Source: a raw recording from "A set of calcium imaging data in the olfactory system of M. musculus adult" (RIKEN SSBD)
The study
In vivo two-photon GCaMP imaging at several stages of the adult mouse olfactory system, comparing activity during nasal airflow with activity during odors at several dilutions.

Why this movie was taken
It is one of many recordings, and its caption gives the stimulus as an increase in nasal airflow (rates unknown); a companion recording in the series uses amyl acetate. It shows olfactory bulb glomeruli; that the signal is from mitral/tufted cell dendrites is inferred. GCaMP (variant not recorded) brightens when calcium rises. Artificial sniffing, one cycle per 0.6 s, is inferred. Stimulus times are not recorded; onset near 43 s is inferred from other trials in the series. Both panels show the same 505 x 24 µm strip, 0.66 µm per pixel. Top: fluorescence in gray, fixed contrast, lightly smoothed. Bottom: dF/F against the mean of 36-41 s, 4 µm blur: black no change, red +30%, yellow +80%, white +150% or more, blue -25%, cyan -50%. There are 253 frames, 0.111 s apart, each the mean of 3 scans, covering 36.0-63.9 s of a 70 s recording. No motion or bleaching correction, so movement or focus drift can mimic signal changes.

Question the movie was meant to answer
Does calcium in these glomeruli change when nasal airflow is increased, and if so where, when and in which direction?

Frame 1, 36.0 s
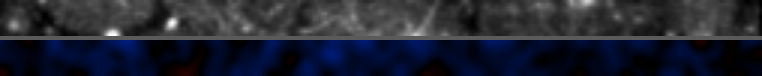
The strip cuts across several olfactory bulb glomeruli, patches of neuropil where the axons of sensory neurons sharing one odorant receptor meet the apical tufts of mitral and tufted cells. Here GCaMP probably reports calcium in those tufts: fine processes run through the neuropil, dark gaps (probably glomerular borders or vessels) interrupt it, and a few compact bright spots could be cell bodies or thick dendrites cut in cross-section.

In other work, many olfactory sensory neurons respond to the mechanical force of air as well as to odorants, so each inhalation can drive glutamate release onto the tufts even in clean air. Periglomerular and short-axon cells provide inhibition that can hold some glomeruli down while others are excited. Raising nasal airflow tests whether that mechanical input recruits particular glomeruli, suppresses others, or shifts them all together.

At this moment the glomeruli are at rest, before the inferred onset near 43 s. Calcium sits slightly below the baseline mean along most of the strip, with only faint positive patches and no glomerulus standing out. So shallow and widespread a dip could be a trough in ongoing sniff-locked activity, but noise or a small focus shift would look the same in a single frame.

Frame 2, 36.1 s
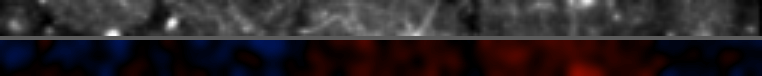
Calcium has probably risen in two neighbouring glomeruli, the ones on either side of the prominent dark gap past the middle of the strip. Within one frame their neuropil goes from slightly below the baseline mean to about +4 to +6% above it, most strongly in a small patch well inside the glomerulus beyond the gap. The glomeruli at the end with the compact bright spots stay slightly low, and the opposite end sits near baseline.

A step of about 0.1 s is fast but plausible for GCaMP in tufts receiving a synchronous burst of sensory input, so this could be the upstroke of a sniff-driven response, with some glomeruli more strongly driven than others. That would make the earlier dip a trough between sniffs. The fibres and bright spots hold their positions, which argues against a large sideways shift but not against a small focus change. Only a repeat about every 0.6 s would support sniff-locking, and this precedes the inferred airflow increase.

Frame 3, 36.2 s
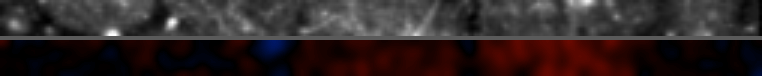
Calcium stays up in the two glomeruli flanking the dark gap, so their rise has lasted two frames and is less likely to be single-frame noise. Their neuropil is modestly above baseline, somewhat more so beyond the gap, while the gap itself stays near or slightly below it. That fits a signal carried by the tufts rather than a brightening of the whole field. The small patch that stood out in the last note has merged into a more even elevation across its glomerulus, so it was probably noise rather than a separately driven group of dendrites.

The glomeruli at the end with the compact bright spots have come back from slightly low to about baseline, apart from one small low patch between them and the active pair. This shift is no larger than frame-to-frame flicker, so it does not show that inhibition was released there. Holding for 0.1 s is compatible with the slow decay of GCaMP after a burst of input, but a small focus change remains possible.

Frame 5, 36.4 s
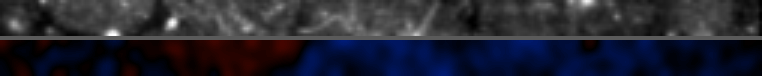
Calcium in the two glomeruli flanking the dark gap has fallen as quickly as it rose, while the fibre-rich neuropil next to them, toward the compact bright spots, has risen. The glomerulus on the near side of the gap drops to about baseline first; the one beyond it keeps a weak patch slightly longer, then both sit modestly below. The neighbour's rise lasts two frames and stops sharply at the narrow dark border between it and the falling pair.

Opposite changes split at a glomerular border make a uniform focus shift less likely, although uneven tissue movement could still do this. If the changes are neural, these glomeruli probably peak at different phases of the sniff. In other work, tufted cells tend to fire earlier in the sniff than mitral cells, which inhibition delays; whether that applies here is a guess.

The fall took about 0.2 s, so my earlier appeal to slow GCaMP decay looks weak: a fast variant or movement is needed. A sniff rhythm predicts another rise in the pair near 36.7-36.8 s.

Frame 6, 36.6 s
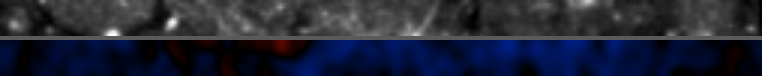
Calcium is now slightly below the baseline mean almost everywhere, including the glomeruli with the compact bright spots, which were mixed around baseline a moment ago. The fibre-rich neuropil has lost most of its rise and keeps only a weak patch against the border with the pair flanking the dark gap. That pair stays low, a little deeper in places, while the opposite end of the strip is nearer baseline.

This resembles the shallow, widespread dip at 36.0 s, about 0.6 s earlier, so it is probably the trough between two artificial sniffs, when sensory input pauses and calcium is cleared from the tufts. The lag fits the inferred cycle, but one repeat is thin evidence, and tissue movement in and out of focus could produce a similar strip-wide dip. Because the fibre-rich neuropil fell after the pair, the neighbours still seem offset in phase. A sniff rhythm predicts that the pair rises first, within the next frame or two.

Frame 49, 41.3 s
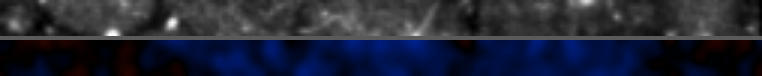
Nearly five seconds on, the glomeruli are in much the same resting state, with calcium cycling around baseline and no lasting rise or fall, as expected before the inferred airflow increase. The pair flanking the dark gap is again in a shallow trough. It has swung by roughly 6-7% either side of baseline in every cycle, at a steady period of 0.60 s. So regular a rhythm supports sniff-locked input to the tufts. The tissue also shifts by up to about 0.1 µm in the same rhythm, so movement may add to the signal.

The rounded glomerulus among the compact bright spots cycles more weakly and peaks on average about 0.1 s after the pair. The fibre-rich neuropil is late by a similar amount, as at 36.4 s, although its rhythm is weak and irregular and it stayed mostly low through the latest cycle. It also swelled slowly to about +11% near 38.8 s before sinking back. Glomeruli therefore probably differ in sniff phase, through input timing or local inhibition; uniform movement would not delay one glomerulus relative to its neighbour.

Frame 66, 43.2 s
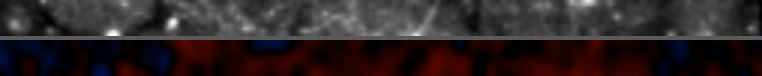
The pair flanking the dark gap is starting another sniff-like rise, and this time the fibre-rich neuropil rises with it, going from about -6% to +4% in one 0.1 s frame. That is slightly more than any one-frame rise it made at rest, and its usual lag of about 0.1 s behind the pair has disappeared. A stronger or more synchronous volley from mechanosensitive sensory axons could recruit it early, and the timing fits the inferred airflow onset. But the peak is no higher than earlier ones, so one upstroke does not establish a response.

At 43.1 s, one frame before this rise, the tissue jumps by about 0.5 µm along the strip, several times its resting jitter. A change in nasal airflow could move the brain in this way, so the jump probably helps to date the onset, but it also means that movement could contribute to so small a gain.

The rounded glomerulus again lagged: it rose about 0.1 s after the pair, stayed up while the pair reached its trough, and is now at about baseline. This strengthens the case for different sniff phases.

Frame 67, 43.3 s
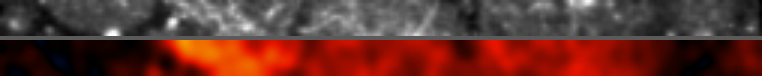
The airflow response has probably begun: calcium jumps in the fibre-rich neuropil from barely above baseline to about +40% on average, and to about +60% in its hottest parts, within one 0.1 s frame. Its largest resting peak was about +11%. The pair flanking the dark gap rises too, to about +20%, while the rounded glomerulus among the compact bright spots stays near baseline. A nearly synchronous volley from sensory axons would explain such a steep rise in the tufts. In other work, airflow can excite these neurons mechanically, so the glomeruli may differ in how strongly their receptor type responds to it.

The neuropil that was weakly modulated at rest is now the most active, so the change is more than a scaled-up resting rhythm. The tissue has come back to within about 0.2 µm of its resting position and the rise stops near the border with the quiet glomerulus, so movement is an unlikely main cause. Whether the rounded glomerulus is unresponsive, inhibited or merely late, as in earlier cycles, remains open.

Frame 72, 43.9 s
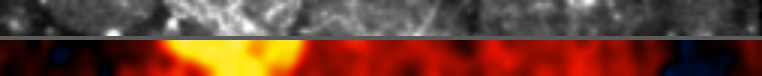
Calcium in the fibre-rich glomerulus climbs to almost +90% within about 0.2 s and stays close to that to 43.9 s, dipping only to about +80% in the trough between sniffs. The side toward the pair flanking the dark gap reaches its peak about 0.1 s after the rest. The pair instead peaks at about +25-30% near 43.4-43.5 s, falls to about +10% by 43.8 s, still above baseline, and is now rising again, close to the expected 0.6 s cycle.

Because the pair's signal drops so quickly, indicator decay alone probably does not explain the plateau. Prolonged sensory input, or glutamate released among the tufts themselves, could hold their calcium up. The response stops sharply at the glomerular borders, while the tissue moves by no more than about 0.5 µm, which favours a glomerulus-specific response over movement or focus drift.

The rounded glomerulus is late again, peaking at about +13% at 43.5 s, a little above its largest resting peak, before sinking to about +5%. That may be a weak airflow response, though one peak so small is not decisive. The glomerulus near the opposite end stays within 2% of baseline after a small early peak, so it shows no inhibition.

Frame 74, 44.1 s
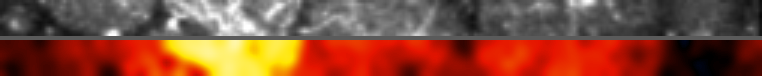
The second sniff-like volley since the inferred onset is reaching the tufts. Calcium in the pair flanking the dark gap climbs from about +20% to nearly +30%, mostly by 44.0 s, about 0.6 s after its previous peak and at much the same height. The fibre-rich glomerulus rises again too, from about +85% to just over +100%. Measured from its last trough, this sniff adds about 20 points, as much as it adds in the pair, so the sniff input rides on a raised level that prolonged drive or incomplete calcium clearance probably maintains.

The rounded glomerulus among the compact bright spots lags again, near +9% at 44.0 s and then rising to about +20% in one frame, and to +30% or more toward the fibre-rich glomerulus. A weak, delayed response is therefore emerging there. Scattered light from the bright neighbour could inflate the change at the dim border, but the far side of the rounded glomerulus rises by more than 10 points in the same frame while the neighbour gains little, so scatter explains the rise poorly; slight movement remains possible. The opposite end stays at baseline.

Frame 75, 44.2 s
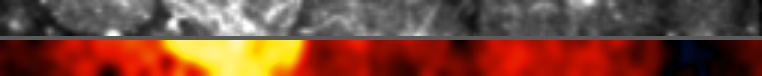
The pair flanking the dark gap is already clearing calcium from its tufts after the second volley. The near-side glomerulus falls from about +27% to +18% in one 0.1 s frame, and its partner beyond the gap from about +30% to +23%. The near side runs slightly ahead, as it did in resting cycles, so airflow seems to raise the pair's calcium without changing this order. Sensory input to the near side may end sooner, or local inhibition may cut it off faster; the movie cannot separate these, and the lead is only a fraction of a frame.

The fibre-rich glomerulus holds just above +100%, even while its neighbour falls, so its drive is evidently separate. The rounded glomerulus goes on rising, to about +27%, one frame after the pair's peak. Rising as the pair falls, and across its whole width, this supports a weak, delayed response over single-frame noise, although uneven movement remains possible.

The glomerulus near the opposite end remains at baseline, with no measurable inhibition.

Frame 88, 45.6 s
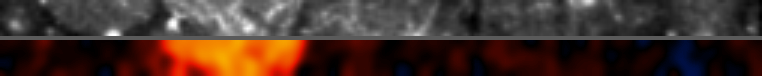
The airflow response is waning, unevenly across glomeruli. Calcium in the fibre-rich tufts has dropped from about +100% to about +54%, with successive crests near +100, +90 and +70%. The pair flanking the dark gap now reaches only about +15-17%, a little over half its earlier peaks, and falls back to about baseline between sniffs. Sensory neuron adaptation, synaptic depression or GABAergic presynaptic inhibition could each weaken the input; with no stimulus times, a brief airflow pulse ending is equally possible. The tissue has stayed within about half a micrometre of its position over the same time, so lateral movement is a poor explanation.

The fibre-rich glomerulus is now clearly sniff-modulated, cresting at 45.3-45.4 s, roughly 0.1 s after the pair, on a raised level that outlasts each trough. So what I called a plateau was a slowly decaying elevation.

The rounded glomerulus weakens in step, from a crest near +27% through about +22% to about +12%, with troughs falling to about +4%; its response is fading but its latest crest is still above its resting range. The glomerulus near the opposite end stays within about 2% of baseline, too little to call inhibition.

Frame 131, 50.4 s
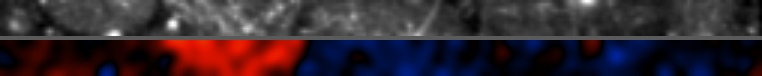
Calcium in the fibre-rich glomerulus has kept declining but has not returned to rest seven seconds after the inferred onset. Its tufts now cycle from about +25% between sniffs to nearly +40% at the crest, still well above their resting range, so airflow is probably still raised and driving adapted input. Slow recovery after airflow ended could look similar.

The pair flanking the dark gap has separated in strength: the glomerulus beyond the gap still crests at about +12%, above its resting peaks, while its near-side partner reaches only about +4%, no more than at rest. Both then dip slightly below baseline, the near side first and more clearly. The fibre-rich tufts crest about 0.1 s later, as around 45.3 s, so their lag behind the pair is reproducible.

The rounded glomerulus has faded to about its resting range. The glomerulus near the opposite end averages only about 1% below baseline and still rises a little with each sniff, so there is no sustained dip that would call for lateral inhibition.

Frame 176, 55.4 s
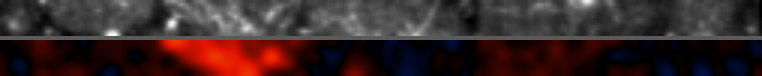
The fibre-rich glomerulus still holds a sniff-modulated calcium elevation about 12 s after the inferred onset, but not at a constant level. It sagged to troughs near +11% around 52.8 s, then recovered to crests of about +36-38% at 54.4-54.9 s, and now cycles between roughly +20% and +30%. A recovery of this kind makes continuing airflow driving adapted input likelier than slow recovery after airflow ended. The strongest signal follows the diagonal fibres instead of filling the neuropil evenly as at 50.4 s. Some dendrites may stay more strongly driven, but slow focus drift could also sharpen these fibres.

At 54.3-54.4 s the rounded glomerulus briefly joined in, reaching about +15%. Beyond the dark gap, the glomerulus crested at about +13% at 54.9 s but only +4% in the latest sniff; its near-side partner barely reaches baseline. The fibre-rich glomerulus has kept its lag of about 0.1 s behind the pair in most cycles. The glomerulus near the opposite end shows only ripples of a few percent, no sustained suppression.

At 55.0-55.2 s the tissue jerks by about 1 µm along the strip and returns, which may mark a change in airflow, as the smaller jump at 43.1 s probably did.

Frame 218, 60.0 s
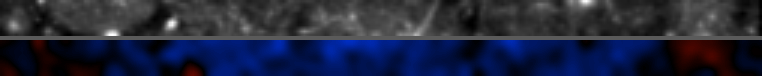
The airflow response has ended. After a last crest of about +31% at 55.5 s, the fibre-rich glomerulus falls to about +9% by 55.8 s and to baseline by 56.4 s, then sinks below it, to about -12 to -3% in the latest sniffs. Calcium in these tufts can thus clear within about a second, so drive must have continued until then. The drop follows the tissue jerk of 55.0-55.2 s, as expected if airflow was stepped down there.

The pair flanking the dark gap drops at the same time. Its near-side glomerulus troughs at about -14% near 57.5 s and still crests below baseline at 59.6 s; beyond the gap, calcium just reaches baseline at its 59.6-59.7 s crest. The depression therefore spans three glomeruli, deepest at first in the near side. Adapted sensory input or lingering inhibition could produce it, but so could slow focus drift or bleaching, because some compact spots dim by a similar amount.

The glomerulus near the opposite end does the reverse. It rises intermittently from about 56 s and averages about +12%, near +20% in its brightest parts, at 59.7 s, slightly after its neighbour beyond the gap. Bleaching cannot explain a gain. However, it showed no clear earlier suppression from which to be released, and its puncta also look brighter, so a local focus change is a serious alternative.

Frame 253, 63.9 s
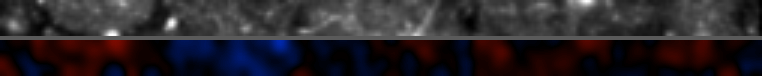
The glomeruli flanking the dark gap are returning to a resting-like sniff rhythm, while the fibre-rich glomerulus has sunk further. From a trough of about -7 to -10% at 63.6 s, the pair climbs within 0.2 s to about +3%; the near side then starts to fall first. Averaged over whole sniffs it is still about 3-5% low, but its near side has recovered from about -10%. The rounded glomerulus is still rising, at about +5%, one frame after the pair's peak, so its lag seems to outlast the airflow response, although the recording stops before its crest.

The fibre-rich tufts go the other way, from an average of about -7% soon after the response to about -11%, and follow the sniff only weakly, between about -13% and -6%. Because their neighbours recover meanwhile, uniform bleaching is an unlikely sole cause. The most strongly driven glomerulus probably keeps adapted sensory input or lingering local inhibition; local bleaching or drift remains possible.

The glomerulus near the opposite end has fallen back to within a few percent of baseline, so its gain was transient, compatible with rebound or focus change.

Overall, airflow probably excited one glomerulus strongly and for many seconds, and its neighbours only weakly; suppression during airflow remains unproven.

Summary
In each glomerulus, sensory axons sharing one receptor drive mitral and tufted cell tufts, where GCaMP probably reports calcium. At rest (36.0-43.1 s) calcium cycled at a steady 0.60 s, by 6-7% in the pair flanking the dark gap, as expected from artificial sniffing. At 43.3 s one fibre-rich glomerulus jumped to about +40% on average in one frame, reaching about +100% by 44.1-44.2 s. Its tufts then declined to crests near +40% at 50 s, still sniff-modulated, sagged around 53 s and partly recovered before 55 s. The pair reached about +30% before fading, and the rounded glomerulus peaked late at about +27%, fading over a few sniffs.

From about 55.5 s the fibre-rich tufts fell to baseline within a second, so the 12 s elevation needed continuing drive, probably adapting sensory input. Afterwards they sank slowly to about -11%, while the pair dropped at once, most on its near side, and largely recovered. A 0.5 µm tissue jump at 43.1 s and a 1 µm jerk at 55.0-55.2 s probably mark airflow going up and down.

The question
Mostly yes for where, when and direction; the cause is less certain. The fibre-rich glomerulus rises strongly at 43.3 s and stays up until about 55.7 s. The pair rises weakly, to about +30%; the near side soon loses its gain and the one beyond the gap keeps a small one. The rounded glomerulus rises briefly and late. The glomerulus near the opposite end stays within a few percent of baseline for most of the response, so no suppression is shown. Sharp borders and movement of at most about half a micrometre during the main rise make drift a poor explanation for it, but not for changes of 5-10%.

In the companion amyl acetate trial of the same field, the same fibre-rich glomerulus rises more (about +120%) over the same 12 s. The opposite-end glomerulus briefly reaches almost +60%, and the one beyond the gap falls by about 8%. The airflow pattern is therefore not a weak copy of the odor pattern, and the rise beyond the gap fits airflow itself. But the strongest responder is also an amyl acetate glomerulus, so traces of odor carried by the stronger flow could drive it. In anesthetized rats, deodorized nasal airflow alone paces mitral/tufted firing (PMC3027679), so mechanical drive is plausible. Stimulus times are unrecorded and this is one airflow trial.

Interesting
1. The fibre-rich glomerulus undershoots after its response and does not recover by 63.9 s. It does so in the odor trial too, by about -16% after a larger response, with its neighbours down only 2-5% and smaller tissue shifts in another direction. This favours a glomerulus-specific after-effect, such as lasting inhibition, hyperpolarization or adapted input, over drift. Confidence is moderate; local bleaching is not excluded. Test: longer recordings with a calcium-insensitive second marker, varied airflow duration and GABA-B blockade.

2. The airflow response falls to about 30% of its early mean, the odor response in the same tufts only to about half, although it was larger. Adaptation that simply grew with tuft activity would predict the opposite, so the airflow input itself may decline faster; indicator saturation could flatten the odor trace. After long odor exposure, habituation in the bulb is mostly peripheral (PMC4585128). Test: image sensory axon terminals and tufts together during airflow and odor steps, with and without presynaptic GABA-B blockade.

3. The rounded and fibre-rich glomeruli cycle about 0.1 s after the pair, clearly at rest and during the response. They may receive later input or contain more mitral dendrites; in other work, sniff-locked calcium peaks cluster in tufted cells but spread widely in mitral cells (PMC7378796). Confidence is moderate: the lag is one frame but recurs over many cycles. Test: faster imaging, sniff-triggered averages and cell-type-specific GCaMP.

